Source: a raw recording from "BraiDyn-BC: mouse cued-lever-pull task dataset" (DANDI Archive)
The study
The collection pairs wide-field calcium imaging of mouse cortex with behavioural measurements over 15 sessions, in which 25 water-restricted, head-fixed mice learned to pull a lever with the right forelimb within 1 s of a tone for water.

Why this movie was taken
It is one task session (training day 7) of female VGluT1-Cre::Ai162 mouse VG1-GC#73, awake. GCaMP6s in excitatory neurons reports population calcium, not single cells, through intact skull. Left panel: blue-excited fluorescence, fixed contrast. Right panel: blue minus violet dF/F (brighter = more active), baseline each pixel's 25th percentile in the clip, -6.4% to +41.5%; some blood-flow signal may remain on vessels. Olfactory bulbs top, visual cortex bottom, left hemisphere left. The clip spans 0-59.4 s, 199 frames about 0.3 s apart, each averaging 9 raw frames, so faster events are blurred. Scale not recorded. Tones (0.2 s) at 3.9 and 8.8 s, both missed; no water. Lever-pull bouts include 13.2-13.5, 16.6-18.1, 22.3-23.6, 32.8-34.0, 36.8-38.7, 47.0-48.3, 53.3-54.8 and 55.9-57.1 s; licks include 8.2-10.3, 15.8-19.9, 21.9-24.8, 31.1-34.0, 36.8-38.8 and 53.3-57.1 s.

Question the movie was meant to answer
Where and when does cortical activity change, and does it relate to tones, pulls, licks or body movement?

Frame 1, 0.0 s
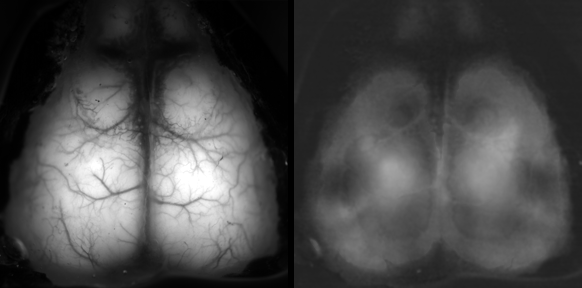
The excitatory neurons of the mouse's dorsal cortex are being filmed through intact skull. The olfactory bulbs lie in front, followed by frontal and motor cortex, then somatosensory cortex, with retrosplenial cortex along the midline and visual cortex behind. Spiking opens calcium channels in these cells and GCaMP6s brightens as it binds the calcium, so each pixel pools many cell bodies and their processes, weighted toward superficial layers. The sensor's slow decay and the frame averaging spread brief bursts over several frames. Motor and somatosensory areas are reciprocally connected, and callosal axons link the hemispheres. In other work, movement and arousal drive much of the cortex together, so the test here is whether tones, pulls and licks each recruit distinct areas.

The cortex is already moderately and unevenly active, before the first tone and outside the recorded pulls and licks. Excitatory populations on both sides are most active in a central patch, probably limb and trunk somatosensory cortex, reaching further anterolaterally on the right. Medial frontal spots and lateral patches, perhaps barrel cortex, are quieter, while posterolateral cortex is intermediate. The near-symmetry suggests shared drive. The load sensor puts body movement at 1.3 times the session average over these first 2 s, so movement is one candidate, alongside posture and spontaneous activity; one frame cannot separate these. Brightness along the midline sinus may be residual blood signal.

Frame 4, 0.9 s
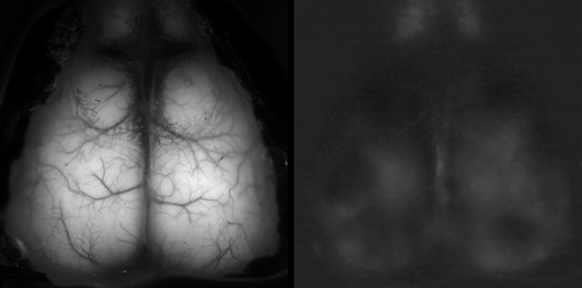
The shared drive to the cortex ends here: excitatory populations in both hemispheres hold their activity until about 0.3 s, then fall together to near baseline by 0.9 s. Frontal and motor areas lose their signal first, and are almost flat by 0.6 s, while the central, probably somatosensory, patches and posterolateral cortex keep a faint remnant, perhaps because they started higher. Firing has probably dropped sharply, leaving calcium to be cleared and GCaMP6s to release it, so spiking likely stopped sooner than the fade suggests. No tone, pull or lick is recorded here, but body movement averages above normal over these 2 s, so the end of a small movement or a spontaneous fluctuation fits best.

The olfactory bulbs peak at about 0.6 s on both sides, while the cortex is already falling. That looks like opposition, but a bulb response that simply lags the cortex by a few tenths of a second would look the same. Mitral and tufted cells express VGluT1, so a change in sniffing could drive it, though residual blood signal cannot be excluded. The midline streak outlasts the cortical decline, supporting a vascular origin there.

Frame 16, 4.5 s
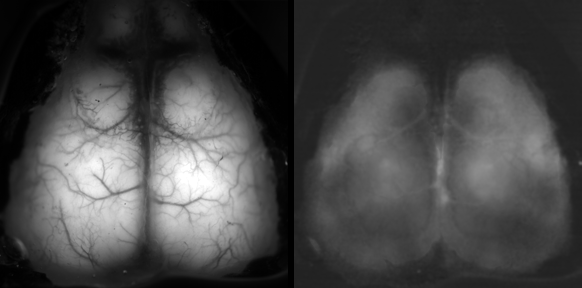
The cortex goes from quiet to broadly active, and the wave starts before the tone. Excitatory populations first fall below baseline at 1.5 s, lowest anterolaterally, rebound across the whole cortex at 1.8 s together with a lone lick contact, and sink again over lateral and central somatosensory cortex at 2.7 s. From 3.0 s, retrosplenial and medial frontal cortex brighten on both sides, with posterior cortex, while the central somatosensory patches stay suppressed. The 3.9 s tone cannot have caused that onset, and body movement is low between 2 and 4 s (0.3 of the session average), so an internal arousal or preparatory change is likelier than a gross movement.

Activity then redistributes. Between 3.9 and 4.5 s central and anterolateral cortex gain roughly 10% dF/F and become strongest, while retrosplenial cortex weakens and medial frontal cortex is overtaken. The mouse starts licking at 4.0 s, 0.1 s after the tone, and body movement rises above average over 4-6 s. Sound, licking and movement therefore overlap, and one trial on an already rising background cannot assign this phase. No pull is recorded.

The olfactory bulbs faded by 1.5 s and have not joined by 4.5 s. The midline sinus and surface vessels brighten by 4.5 s, suggesting some residual blood signal or scattered cortical light.

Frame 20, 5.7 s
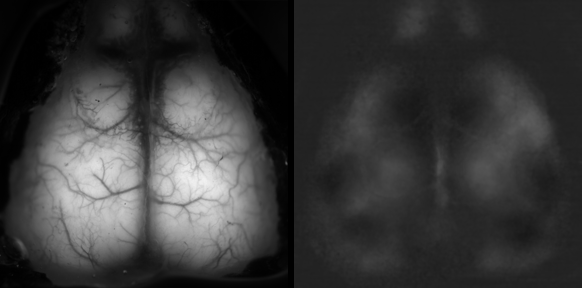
The broad cortical activation peaks and then shuts down, about 1 to 2 s after the tone and just after licking ends. Excitatory populations in the central, probably limb and trunk, somatosensory patches intensify through 4.8-5.1 s, joined on the right by a band reaching anterolateral cortex. The last lick contact is at 4.7 s, so the peak trails it by about 0.4 s, within reach of sensor lag. Activity then drops steeply: medial frontal areas and the lateral, perhaps barrel, patches darken first, while central, anterolateral and posterior remnants persist at 5.7 s. Uneven withdrawal of drive or local inhibition could explain this order, with calcium clearance and sensor decay prolonging the tail.

The olfactory bulbs brighten from 4.8 s, peak at about 5.1-5.4 s and are still bright as the cortex quiets. Their rise trails the cortical rise by about half a second, so they look like a delayed follower rather than an opponent, perhaps through altered sniffing. Licking and body movement, both recorded over this activation, explain it at least as well as the tone. Surface vessels fade with the cortex, favouring scattered light over a slow blood response.

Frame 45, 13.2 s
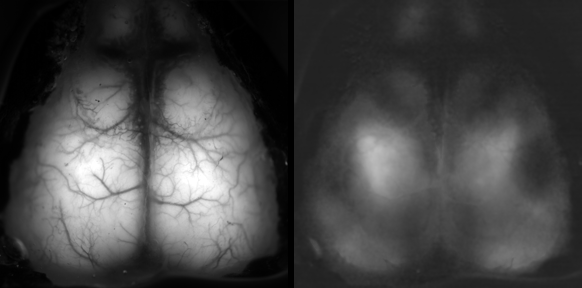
The cortex runs through two activations separated by a shutdown, and each begins before the event it might be assigned to. After a deep suppression at 7.5-7.8 s, it repeats the earlier pre-tone pattern: by 8.1 s medial frontal, retrosplenial and posterior populations rise slightly while central somatosensory cortex is still below baseline. The central patches are up at 8.4 s and higher by 8.7 s, with licking from 8.2 s, before the 8.8 s tone. By 9.6 s central patches and a frontal-to-anterolateral band are active on both sides. The same change in pattern followed the first tone, again with licking, so orofacial movement could drive the band, and the tone's contribution cannot be isolated. The band fades by 10.8 s, after licking ends, while the central patches persist and posterior cortex strengthens.

Anterior and central cortex is suppressed at 12.0 s. In the frame just before the pull, 12.9-13.2 s, central cortex is already rising, fastest in its left anterolateral part, opposite the pulling limb, and it intensifies at pull onset. This suggests forelimb sensorimotor recruitment that starts with preparation or with movement of the limb before the lever moves. Body movement is also more than three times average over 12-14 s, and right-sided activity may reflect bracing or callosal drive. The olfactory bulbs brighten with the cortex by 9.6 s, which fits a delayed follower.

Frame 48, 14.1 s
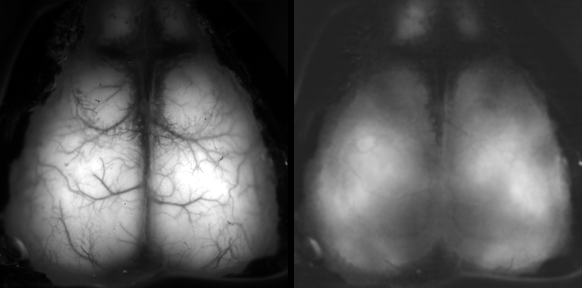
The pull's focal response turns into a broad activation within about 0.6 s of the pull ending, and its centre moves laterally. Excitatory populations in the left central, probably forelimb, patch are strongest at 13.2-13.5 s, fitting the right-limb pull. Lateral cortex, probably barrel field, and the posterolateral zone behind it then join on both sides: they are rising at 13.5-13.8 s and exceed 20% dF/F by 14.1 s, filling most of the previously quiet lateral area. The right leads slightly in lateral cortex, and the right central patch has caught up with the left, whose peak softens.

The bias toward the hemisphere opposite the pulling limb is therefore brief, and the later phase is nearly symmetric, so forelimb output alone explains it poorly. A lick contact at 14.1 s comes too late to start it. Body movement is strong throughout, 3.3 times average over 12-14 s and 2.0 after that, so whole-body movement, perhaps with whisking, is likelier. The olfactory bulbs brighten in parallel, and sniffing and whisking are often coupled in rodents (PMC4887653), but neither is measured here. Frontal cortex rises moderately, while retrosplenial and medial posterior cortex stay comparatively quiet, so the recruitment is broad but not uniform.

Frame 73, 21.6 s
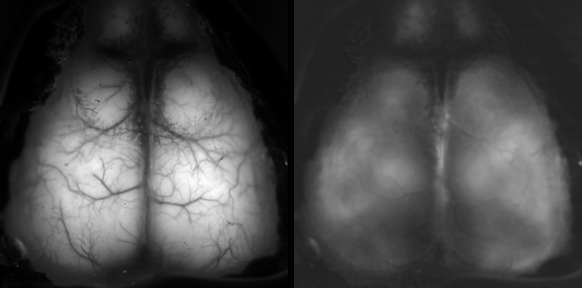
The cortex switches between two bilateral networks during sustained strong body movement, and neither follows pulling or licking one-to-one. At 15.3 s, excitatory populations in lateral, probably barrel and orofacial, cortex are strongest and frontal motor cortex is high, while the central, probably limb and trunk, patches are lower though still active. This begins before licking (15.8 s) and the second pull (16.6 s) and peaks on the right, above 40% dF/F, at 15.9-16.2 s, fitting whisking or movement preparation, though causation is untested. A smaller lateral rise at 18.9 s again comes just before a pull, at 19.3 s.

The central patches strengthen by 16.5 s, just before the second pull, and dominate near its end at 18.0 s, when left lateral cortex has become much the quieter. They still dominate at 20.4 s, half a second after a pull and licking end at 19.9 s, while body movement runs at about three times average. Their near-symmetry suggests posture, bracing or hindlimb movement alongside forelimb output. Lateral cortex refills by 21.3 s, before licking at 21.9 s, although it stays weak during some licking.

Retrosplenial cortex stays low throughout and posterior cortex falls by 18.3 s, so drive is regional. The midline sinus signal appears, vanishes and returns within about a second, faster than expected from slow blood-volume changes; the cortex barely moves sideways at these moments, so its origin stays uncertain.

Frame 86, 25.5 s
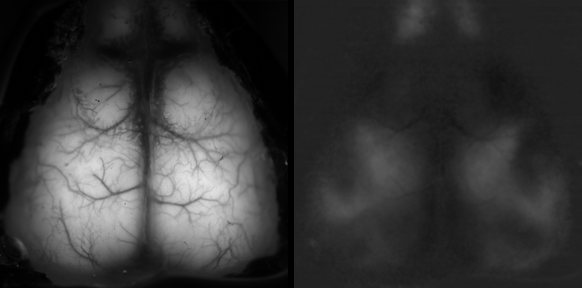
The cortex returns to its central network around the next pull, sustains it through licking, then shuts down as licking ends. Overall activity first dips by 22.2 s, with left lateral cortex losing most. During the pull, excitatory populations in the central, probably limb and trunk, patches strengthen on both sides, while lateral, probably barrel, cortex and medial frontal cortex stay weak. Body movement is at its highest so far, 3.7 times average over 22-24 s, so the near-symmetry fits whole-body bracing or posture alongside forelimb output. The central patches outlast the pull, and by 24.3 s active bands end in bright posterolateral foci around the quiet lateral zones, perhaps reflecting selective inhibition or lower whisker drive.

Lateral cortex refills briefly on both sides at 24.6 s and is falling again by 24.9 s. By 25.5 s nearly all cortex has dimmed, leaving faint central and posterolateral remnants, while right anterolateral frontal cortex falls just below baseline. Collapse within 0.7 s of the last lick suggests that shared movement or arousal drive has ended. The olfactory bulbs are still bright, as expected if they lag the cortex. The midline sinus flashes at 21.6 and 22.8 s but not at 22.2 s, too quick for slow blood volume; sideways brain movement is negligible then, so pulsatile flow or movement in depth are possible.

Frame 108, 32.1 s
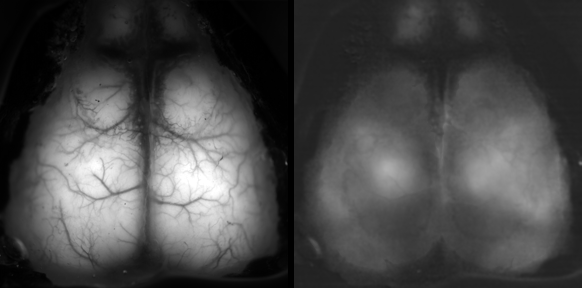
The cortex cycles through a deep shutdown and weak activations that accompany brief pulls and licks, then is strongly recruited as sustained licking gets under way. It falls well below baseline at 26.1 s, deepest anterolaterally. Medial frontal, central and lateral populations then rise by 26.7 s with a short pull and lick at 26.6-26.8 s, and posterior cortex falls below baseline by 27.6 s. At 28.8 s another weak, diffuse rise, with retrosplenial cortex slightly favoured, accompanies a pull and lick at 28.5-29.0 s. By 30.0 s, about a second after they end, central somatosensory and anterolateral frontal cortex take over. Body movement is only modestly above average, about 1.2 to 1.6, which may explain why these responses stay small.

Most cortex then drops to or below baseline by 30.9 s, the right anterolateral focus, perhaps orofacial cortex, fading last, just before a brief pull and the start of licking at 31.1 s. By 32.1 s both hemispheres are active, central patches most, with the right extending laterally. Licking, rising body movement, arousal and preparation for the 32.8 s pull could all contribute. The sharp-edged midline signal follows the sinus, so it should not be read as neural activity.

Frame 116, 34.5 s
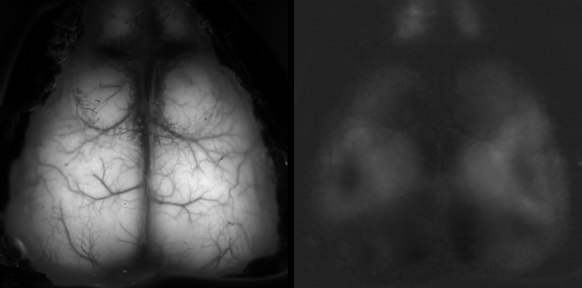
The cortex is recruited more widely just before the long pull, then narrows to its central network and winds down before the pull ends. At 32.4 s, with licking under way and the lever not being pulled, excitatory populations in lateral cortex, probably barrel and orofacial, surge on both sides and frontal motor cortex rises, joining central patches that were already strong. As before the second pull, a lateral surge comes less than a second ahead of the lever movement, which fits whisking or preparation.

During the pull, lateral cortex drops out first, on the left by 33.0 s and the right by 33.3 s, while the central, probably limb and trunk, patches stay strong. The quiet lateral zones sit inside active rims, so local inhibition or loss of whisker input is plausible. Frontal and central activity is already falling by 33.3-33.6 s, although pulling and licking last until 34.0 s, so the end of pulling and licking cannot by itself explain this shutdown. Body movement drops from 2.8 to 0.7 of the session average across 34 s, too coarsely sampled to say whether it eased first.

By 34.5 s medial posterior cortex is at or below baseline. The olfactory bulbs dim during the surge and rebrighten as cortex quiets, perhaps reflecting altered sniffing.

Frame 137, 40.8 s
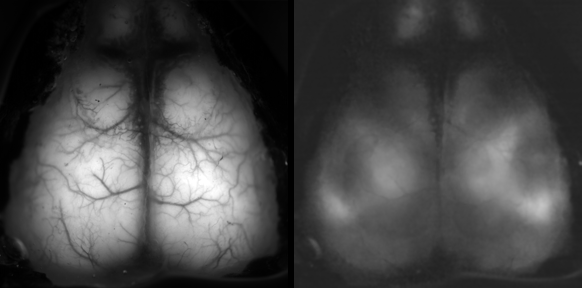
The cortex is recruited only weakly by a long pull made with little body movement, then activates strongly when the body moves more. Excitatory populations in central and lateral cortex first fall below baseline by 35.4 s. At 36.6 s, just before the pull, retrosplenial, medial posterior and medial frontal cortex are relatively active while anterolateral and central cortex stay suppressed, repeating the medial pattern that came before earlier activations.

During the pull and licking, from 36.8 s, modest activity moves into central and then anterolateral cortex, never above about 10% dF/F, and posterior cortex dips at 37.8 s. The load sensor reads only 0.3 of average over 36-38 s, so pulling and licking alone do not set response size.

By 39.6 s, with neither recorded, the central, probably limb and trunk, patches dominate, and they keep growing into a short pull at 40.5-40.9 s while body movement reaches nearly three times average. By 40.8 s activity is nearly cortex-wide, with matched posterolateral foci at the ends of the active rims, where bright foci also appeared at 24.3 s. They could be association or auditory cortex, but no tone sounds here. The olfactory bulbs, dark at 36.6 s, brighten along with the cortex, perhaps through altered sniffing.

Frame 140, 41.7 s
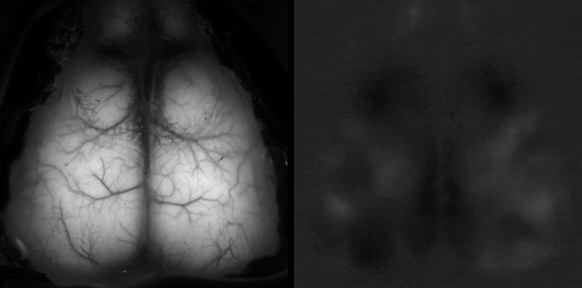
The cortex shuts down within about 0.9 s of the brief pull ending at 40.9 s, as body movement falls from nearly three times average to below it. The trigger was probably the end of that movement, perhaps with a drop in arousal. Retrosplenial and medial posterior populations weaken first, by 41.1 s, while frontal cortex still holds its activity. Frontal cortex then falls steeply, and by 41.7 s matched anterolateral frontal zones, retrosplenial cortex and left posterior, probably visual, cortex are below baseline. Faint activity survives in the central patches, the posterolateral foci and the right anterolateral band, mostly where signal had been strongest, so residual calcium and slow GCaMP6s decay may explain it.

The dips imply less firing than in the usual quiet state, through withdrawn drive or active inhibition. The uncorrected fluorescence also reaches or dips below its own baseline in these frontal and retrosplenial zones, so the blood-flow correction did not create them. The olfactory bulbs fade along with the cortex here, within about a frame of it.

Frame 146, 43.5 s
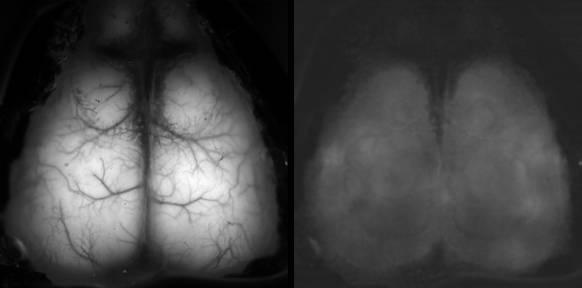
The cortex sinks into its deepest suppression so far in this clip, by a small margin, then is recruited almost everywhere within about 1 s around a brief pull and lick. By 42.3 s, excitatory populations in anterolateral frontal and lateral-to-central somatosensory cortex are far below baseline on both sides, while medial frontal cortex is relatively spared and posterior, probably visual, cortex is already rising. Loss of shared excitatory drive or active inhibition could produce this matched shutdown; the rapid reversal and a matching dip in the uncorrected fluorescence make blood-flow error a poor explanation.

Recovery is ordered and starts before the pull at 43.1 s: frontal motor cortex rises at 42.9 s, medial frontal and lateral, perhaps barrel, cortex surge by 43.2 s, and the central patches fill in last, by 43.5 s, with licking from 43.3 s. The early frontal rise fits preparation, the later spread movement feedback. Retrosplenial cortex stays low until 42.9 s, so its early lead is not obligatory. Whole-body movement is below average here (0.7), so the even final activation points to the pull and lick, arousal or whisking rather than large movement, although visible vessel edges suggest some blood or motion signal. The olfactory bulbs dip slightly, then return near baseline without joining the surge.

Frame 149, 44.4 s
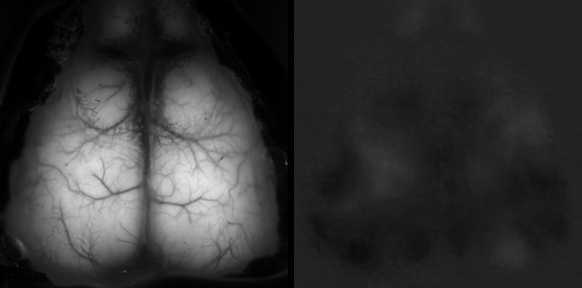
The cortex narrows its near-global activation into the familiar central network, then shuts down within about 0.6 s, as the brief pull (to 43.5 s) and licking (to 43.8 s) end. By 43.8 s, excitatory populations in the central, probably limb and trunk, patches and the right anterolateral band strengthen, while retrosplenial and medial posterior cortex already fall. The even pattern at 43.5 s was therefore a brief early phase, not a separate sustained state. The anterolateral activity during this licking resembles the bands seen with licking at 4.5 and 9.6 s.

Frontal and lateral cortex then lose activity by 44.1 s, leaving the central patches and, on the left, an active rim curving behind the quiet lateral, perhaps barrel, zone. By 44.4 s lateral, frontal and left posterior areas are at or below baseline; only weak central, right anterolateral and right posterior, probably visual, remnants persist. The uncorrected fluorescence falls just as fast, so the blood-flow correction did not create the drop, and firing has probably stopped abruptly as shared drive ended. The olfactory bulbs rise slightly at 43.8-44.1 s, a few tenths of a second behind the cortex.

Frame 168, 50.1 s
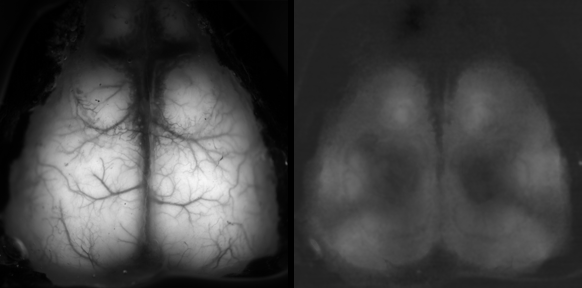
The cortex repeats its suppression, lateral surge and central narrowing around a pull that starts with brief licking, then begins another broad activation with the central patches left out. Weak retrosplenial activity at 45.3 s, just after a momentary pull at 45.1 s, gives way to deep suppression of central and anterolateral cortex by 46.2 s, with medial areas spared. Medial frontal cortex is up by 46.8 s, before the pull. Early in the pull, at 47.1-47.7 s, frontal, anterolateral and lateral, perhaps barrel or orofacial, populations are active on both sides while the mouse licks (47.0-47.5 s); by the pull's end, without licking, only the central, probably limb and trunk, patches stand out. The order resembles 42.3-44.4 s, also around a short pull and lick, so it probably belongs to preparing and making such movements.

Suppression at 49.2 s is the deepest yet across the cortex but is mildest in posterior and retrosplenial cortex. From 49.8 s medial frontal, lateral and posterior populations surge, about 0.3 s before a pull at 50.1 s, fitting preparation, arousal or whisking. Body movement stays below average throughout (0.5-0.7). The olfactory bulbs brighten at 48.3 s, trailing the cortical response, and the left dips during this surge. Sharp vessel signal at 47.4 s suggests motion or blood.

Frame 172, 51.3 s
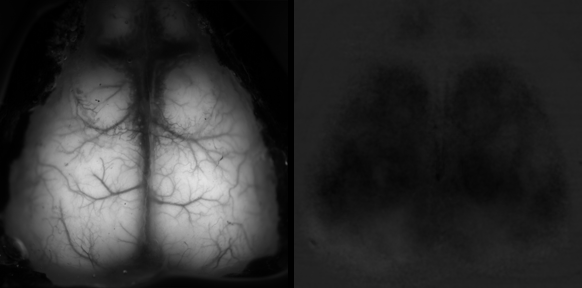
The cortex completes its broad activation during a brief pull (50.1-50.4 s) and lick (50.3-50.5 s), then collapses into widespread suppression within about 0.9 s. By 50.4 s excitatory populations in the central, probably limb and trunk, patches have filled in, making activity nearly even, as at 43.5 s, again at the end of a short pull. Medial frontal and retrosplenial cortex then lose activity first, by 50.7 s, while anterolateral, lateral and posterior populations hold on, more on the right. By 51.0 s only weak right anterolateral and posterior activity is clear.

The central patches never become dominant, so the central narrowing seen after earlier surges is not obligatory. Body movement is below average here (0.7), which fits a central network driven by whole-body movement or posture.

By 51.3 s frontal, central and lateral cortex are below baseline on both sides, deepest in left lateral and central zones, while posterior, probably visual, cortex is largely spared. This repeats the 49.2 s pattern about 2 s later, suggesting alternating withdrawal and return of shared drive. The uncorrected fluorescence dips equally, so the correction does not explain it. The olfactory bulbs dim slightly too.

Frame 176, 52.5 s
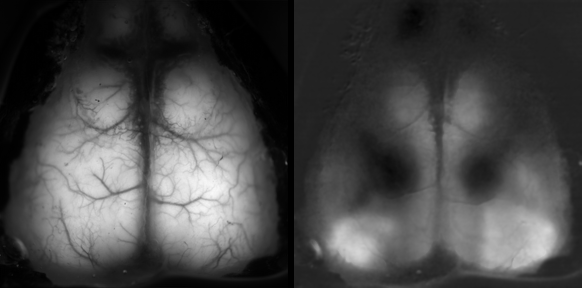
The cortex deepens its sensorimotor suppression, then recovers from its edges inward, with posterior, probably visual, cortex becoming by far the strongest area. At 51.6 s, central and lateral populations sink far below baseline on both sides. By 51.9-52.2 s, medial frontal and lateral, perhaps barrel, cortex rise, while visual cortex strengthens mainly on the left. The right catches up abruptly by 52.5 s, its activity stopping at a sharp medial edge that probably marks the border with less active retrosplenial cortex.

The central, probably limb and trunk, patches stay low throughout, so drive is returning selectively. No tone, pull or lick is recorded and body movement is low (0.4 of average over 52-54 s), but pulling and licking begin 0.8 s later, so arousal, whisking or preparation could contribute. Visual input or eye movement could explain the posterior surge, but neither was reported. The cortex shifts slightly forward or back at 52.5 s, the largest displacement of the recording though under a fifth of a pixel, so crisp vessels there carry some motion signal. The left olfactory bulb darkens alongside the suppressed central patches.

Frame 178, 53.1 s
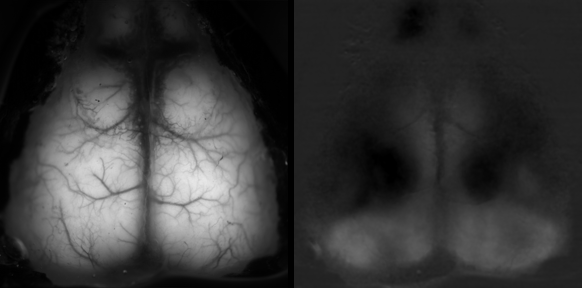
The cortex loses its posterior surge before the mouse pulls or licks, so this activity does not build steadily into the movement 0.2 s later, which weakens my preparation reading. Excitatory populations in medial frontal and lateral, perhaps barrel, cortex fade through 52.8 s to near or below baseline by 53.1 s. The central, probably limb and trunk, patches sink further, and the suppression spreads into anterolateral cortex on both sides. The uncorrected fluorescence dims too, so the blood-flow correction alone is unlikely to produce the fall.

Posterior cortex stays above baseline but loses its internal contrast. On the right, the middle of the probably visual area fades more than its medial and lateral edges, and its border with retrosplenial cortex softens as the two approach similar levels. A brief drive centred on visual cortex has probably ended, leaving weaker shared input or residual calcium. The left olfactory bulb stays dark, together with the central patches.

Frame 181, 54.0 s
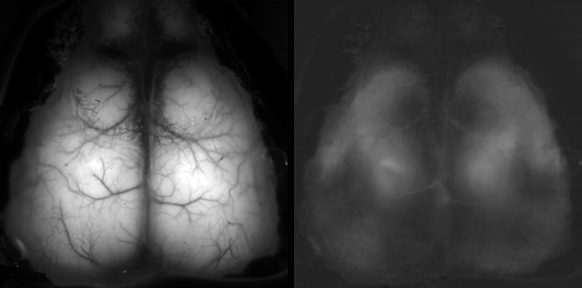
The cortex swaps its posterior-dominant state for a sensorimotor one as pulling and licking begin at 53.3 s. Suppression lifts almost everywhere by 53.4 s, leaving left posterior, probably visual, cortex strongest. By 54.0 s excitatory populations in the central, probably limb and trunk, patches have gone from deepest suppression to strong activity, joined by matched anterolateral bands. The uncorrected fluorescence brightens in the same patches, supporting a real calcium rise.

The anterolateral bands probably include orofacial and lick-related motor cortex. They also appeared with licking at 4.5 and 9.6 s, and around the 47.0 s pull they were active while the mouse licked and weakened once licking stopped although pulling continued, so licking is a plausible but unproven contributor.

Medial frontal cortex is overtaken and looks relatively dark by 54.0 s, and retrosplenial and posterior cortex fade, so drive is redistributed. A lateral and medial frontal rise came 0.8 s before the pull but had already faded, so no strong lateral surge leads directly into this activation. The left olfactory bulb returns to near baseline. Bright vessel lines suggest some residual motion or blood signal.

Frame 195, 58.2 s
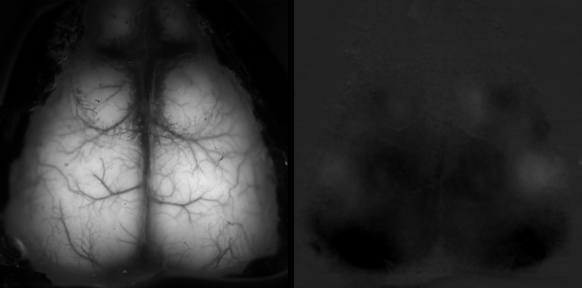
The cortex responds strongly to the first pull, more weakly to the second, then shuts down with posterior cortex now included. Excitatory populations in the central, probably limb and trunk, patches peak by 54.6 s, then fade with the anterolateral bands by 55.5-55.8 s, while licking continues. This weakens my lick-related reading of the bands. During the second pull, from 55.9 s, the central patches partly recover by 56.4 s, joined by a left posterolateral arm, while frontal cortex stays low. Body movement steps down in parallel, from 2.1 times average over 54-56 s to 1.6 and then 0.3, so response size follows how much the body moves better than whether the mouse is pulling or licking.

After both stop at 57.1 s, right-sided activity shifts laterally by 57.6 s. By 58.2 s central and retrosplenial cortex are below baseline, leaving a right lateral, perhaps barrel, focus and a weak right medial frontal spot. Posterior, probably visual, cortex dips at 55.5 s, partly recovers, then falls deepest on both sides, unlike its sparing at 49.2 and 51.3 s. The uncorrected fluorescence falls as much there, so visual drive has probably been withdrawn or inhibited. The olfactory bulbs stay bright at 55.5 s after the cortical peak and fade by 58.2 s.

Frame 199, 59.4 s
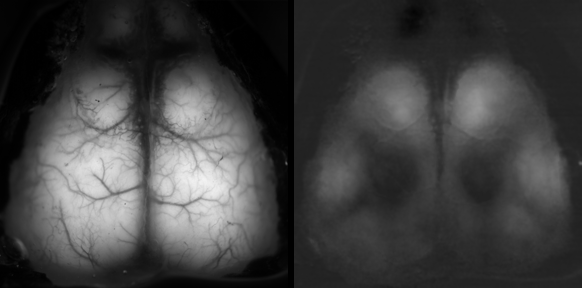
The cortex passes through another deep suppression and ends the clip in a frontal and lateral activation that leaves out the central patches, arriving together with a pull at 59.4 s. Suppression shifts forward as posterior, probably visual, cortex recovers: central and anterolateral populations sink on both sides by 58.5 s, and by 58.8 s left lateral and right anterolateral cortex are lowest, while medial frontal cortex is spared. Medial frontal, retrosplenial and posterior populations then rise by 59.1 s, before the pull. Within another 0.3 s matched frontal, probably motor, areas become strongest, followed by lateral, perhaps barrel, cortex, with the central, probably limb and trunk, patches only near baseline.

This resembles 50.1 s, also at the start of a brief pull, but favours frontal over posterior cortex. Frontal activity that begins before the lever moves fits movement preparation, with arousal or whisking as alternatives, while body movement is low (0.3). The clip ends before any central filling could be seen. The left olfactory bulb darkens from 58.5 s, with the suppressed central patches. Overall, a medial-to-central sequence recurs around many pulls, but its size and central component go with body movement better than with tones, pulls or licks alone.

